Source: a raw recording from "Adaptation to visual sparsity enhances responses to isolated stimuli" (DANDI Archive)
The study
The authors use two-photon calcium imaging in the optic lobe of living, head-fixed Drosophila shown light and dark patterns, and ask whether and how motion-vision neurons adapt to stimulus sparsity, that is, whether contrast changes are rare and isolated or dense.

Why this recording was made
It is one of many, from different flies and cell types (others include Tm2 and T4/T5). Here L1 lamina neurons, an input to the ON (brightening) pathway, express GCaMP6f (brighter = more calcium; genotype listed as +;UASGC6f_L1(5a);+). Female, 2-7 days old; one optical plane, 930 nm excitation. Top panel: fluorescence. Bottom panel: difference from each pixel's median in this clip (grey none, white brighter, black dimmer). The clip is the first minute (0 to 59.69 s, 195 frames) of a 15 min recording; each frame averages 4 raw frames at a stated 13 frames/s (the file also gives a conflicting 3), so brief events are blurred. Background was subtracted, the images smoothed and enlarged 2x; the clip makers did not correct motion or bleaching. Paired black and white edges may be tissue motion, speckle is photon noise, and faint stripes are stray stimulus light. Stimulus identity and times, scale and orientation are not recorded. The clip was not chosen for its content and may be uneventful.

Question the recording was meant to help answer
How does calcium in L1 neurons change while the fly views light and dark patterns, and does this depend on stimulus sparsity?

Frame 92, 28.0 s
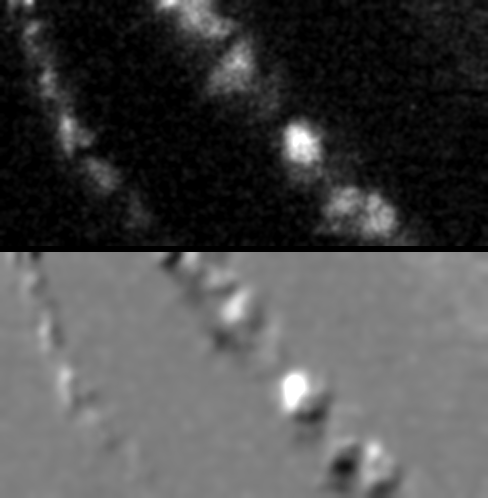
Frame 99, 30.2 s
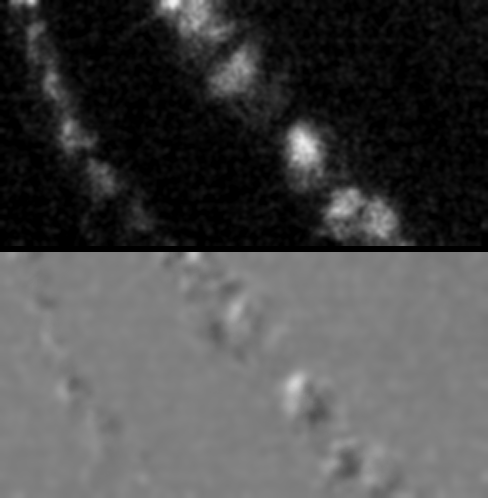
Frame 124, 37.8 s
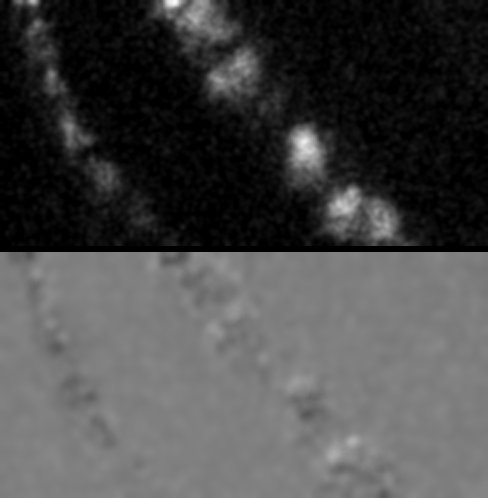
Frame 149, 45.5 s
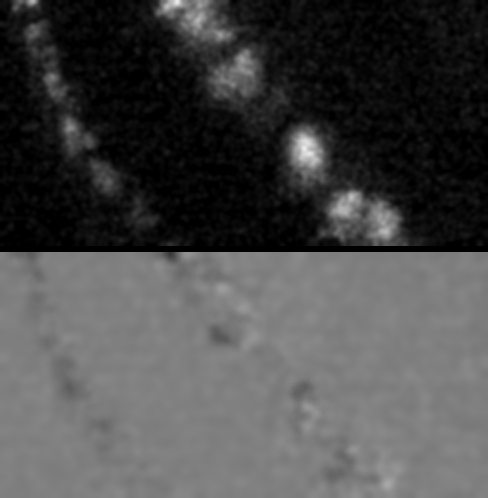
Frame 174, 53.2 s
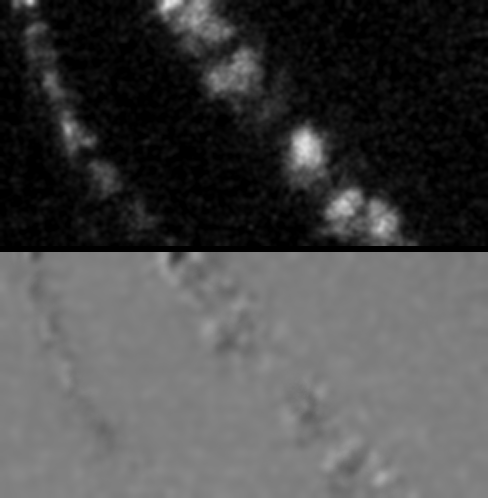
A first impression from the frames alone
Calcium rises run along the L1 columns in alternating directions under steady overall light. Seen: near 27 and 56 s the rise starts at the cluster end. Near 40 and 47 s it starts at the far end: at 47.7 s the cluster end is bright while the middle and far columns are already dim, and at 56.0 s the cluster end is bright before the middle. Flash-evoked rises instead involve all columns within about one frame. Noise from stray light shows no full-field step at these times, and another L1 fly responds at about the same times (earlier notes). Established: L1 columns map neighbouring points of visual space and depolarize to darkening. Inference: a dark feature crosses these receptive fields in both directions and is narrow, or is followed by brightening, because columns behind it fall within about a frame. Less likely, retinal muscles shift the receptive fields across a static pattern; the match in another fly argues against this unless the retinal movements are themselves stimulus-locked.

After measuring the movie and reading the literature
Activity sweeps both ways along fly vision neurons
In a fly watching patterns, activity ran along a row of neighbouring vision cells one way twice and the other way once, and a second fly showed the same order in the two clearest cases, so the cells were most likely following something moving across the screen.

First, what could not be tested: there is no stimulus record, the retina was not filmed and the source paper could not be read. The cause of the sweeps and the polarity of any moving feature are therefore inferred.

L1 neurons form a map in which neighbouring columns look at neighbouring points in space. In 3 of the 4 events named by the first reader, calcium rises pass along the strand of L1 terminals in order: far end to top at 40 s (rho -0.90) and 47 s (-0.99), top to far end at 56 s (+0.94), over about 0.5-0.7 s. Without choosing a window, the difference between the two ends reverses sign beyond 3 SD at these three times and nowhere else, and in 0 of 8 synchronous windows. Simulated synchronous events with real noise reproduce the order with p 0.0003 or less. The 27 s event fails: its order is weak and the tissue was moving.

Some measurements went the other way. Seven-frame windows weaken the 40 and 47 s orders, coarser bins abolish the 40 s order, and one of seven flashes shows a moderate order.

A second fly, rec_16123724, repeats 2 of the 3 events clearly, with the same directions at 47 s (rho -1.00) and 56-57 s (+1.00); at 40 s it is weak. A third fly shows no order at 40 s in its stable frames and cannot be tested otherwise. The claim thus covers two flies, and only the 47 and 56 s sweeps firmly in both.

Stray light follows the flashes but is flat during the events. A corner glow pulses four times in two flies, with offsets that flip sign between sweeps, as different receptive field positions would give (inference). The likeliest explanation is a feature moving in alternating directions across the screen. Retinal movement over a static pattern is possible in head-fixed flies (PMC10103069), but would have to occur at matching times and directions in two flies. Frame averaging blurs lags rather than creating a shared order.

A dark bar remains only the likelier polarity: L1 rises at darkening (PMC8967382), but a light bar's trailing edge would also do, and the dataset abstract reports positive responses to both polarities when stimuli are sparse.

This is ordinary retinotopy. L1 imaging during moving edges is published, and opening recordings with moving edges is documented practice elsewhere (PMC13211874). The finding helps to date stimuli in these clips, and is not new biology.

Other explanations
1) Tissue motion or tilt (about 0.03 for 47 and 56 s; open for 27 s): shifts are at most 0.6 px at 40 and 56 s but about 1 px around 47 s; order unchanged without registration and repeated in a second fly. Motion in depth could not be measured. 2) Retinal muscles shifting receptive fields over a static pattern (about 0.04): retinal movements shift receptive fields and activate visual neurons in head-fixed flies (PMC10103069). The needed test, filming the retina, cannot be run; agreement of timing and direction in two flies is the only evidence against. Stimulus-locked tracking would itself need a moving stimulus. 3) Stray projector light: flat at the events although the same measure follows the flashes; it cannot order columns. 4) Spread between columns or spontaneous activity (about 0.02): flashes are near-synchronous, direction reverses, times match in two flies. 5) Processing: averaging four raw frames blurs and could shorten or hide lags but does not create an order common to two flies; background subtraction acts on the whole field; 1-px smoothing makes neighbouring bins alike, which the simulation with real noise allows for. Excerpting to one minute leaves each direction with one or two sweeps.

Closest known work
Nearest opened: PMC8967382 (passages), L1 axon terminals with GCaMP6f viewing moving ON edges, responses negative to brightening and positive to darkening. Same cell type, indicator and kind of stimulus; differs in that single-terminal responses in M1 are described, with no order across columns in the passages read. PMC13211874 (passages): lamina signals pass retinotopically to the medulla, and every T4/T5 recording opens with ON and OFF edges in four directions; other cells, another lab. PMC10103069 (passages): retinal movements shift receptive fields; bears on a rival. PMC8371135 (passages): Tm9 receptive fields mapped with bars. What is left as new: nothing in principle, only the timing and direction of likely stimuli in these clips.

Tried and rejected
Bright M1 row: changes small and dominated by motion, neither for nor against. Direction of travel within the corner glow: differences of at most about 0.5 s between sub-regions, not judged reliable. Seven-frame windows for the main clip: lose the 40 and 47 s order, reported as evidence against. rec_16123914: no order at 40 s in stable frames, otherwise untestable. T4/T5 and Tm2 clips: no usable match of timetable. A remembered paper id was not in the open collection, and a title search did not return that paper.

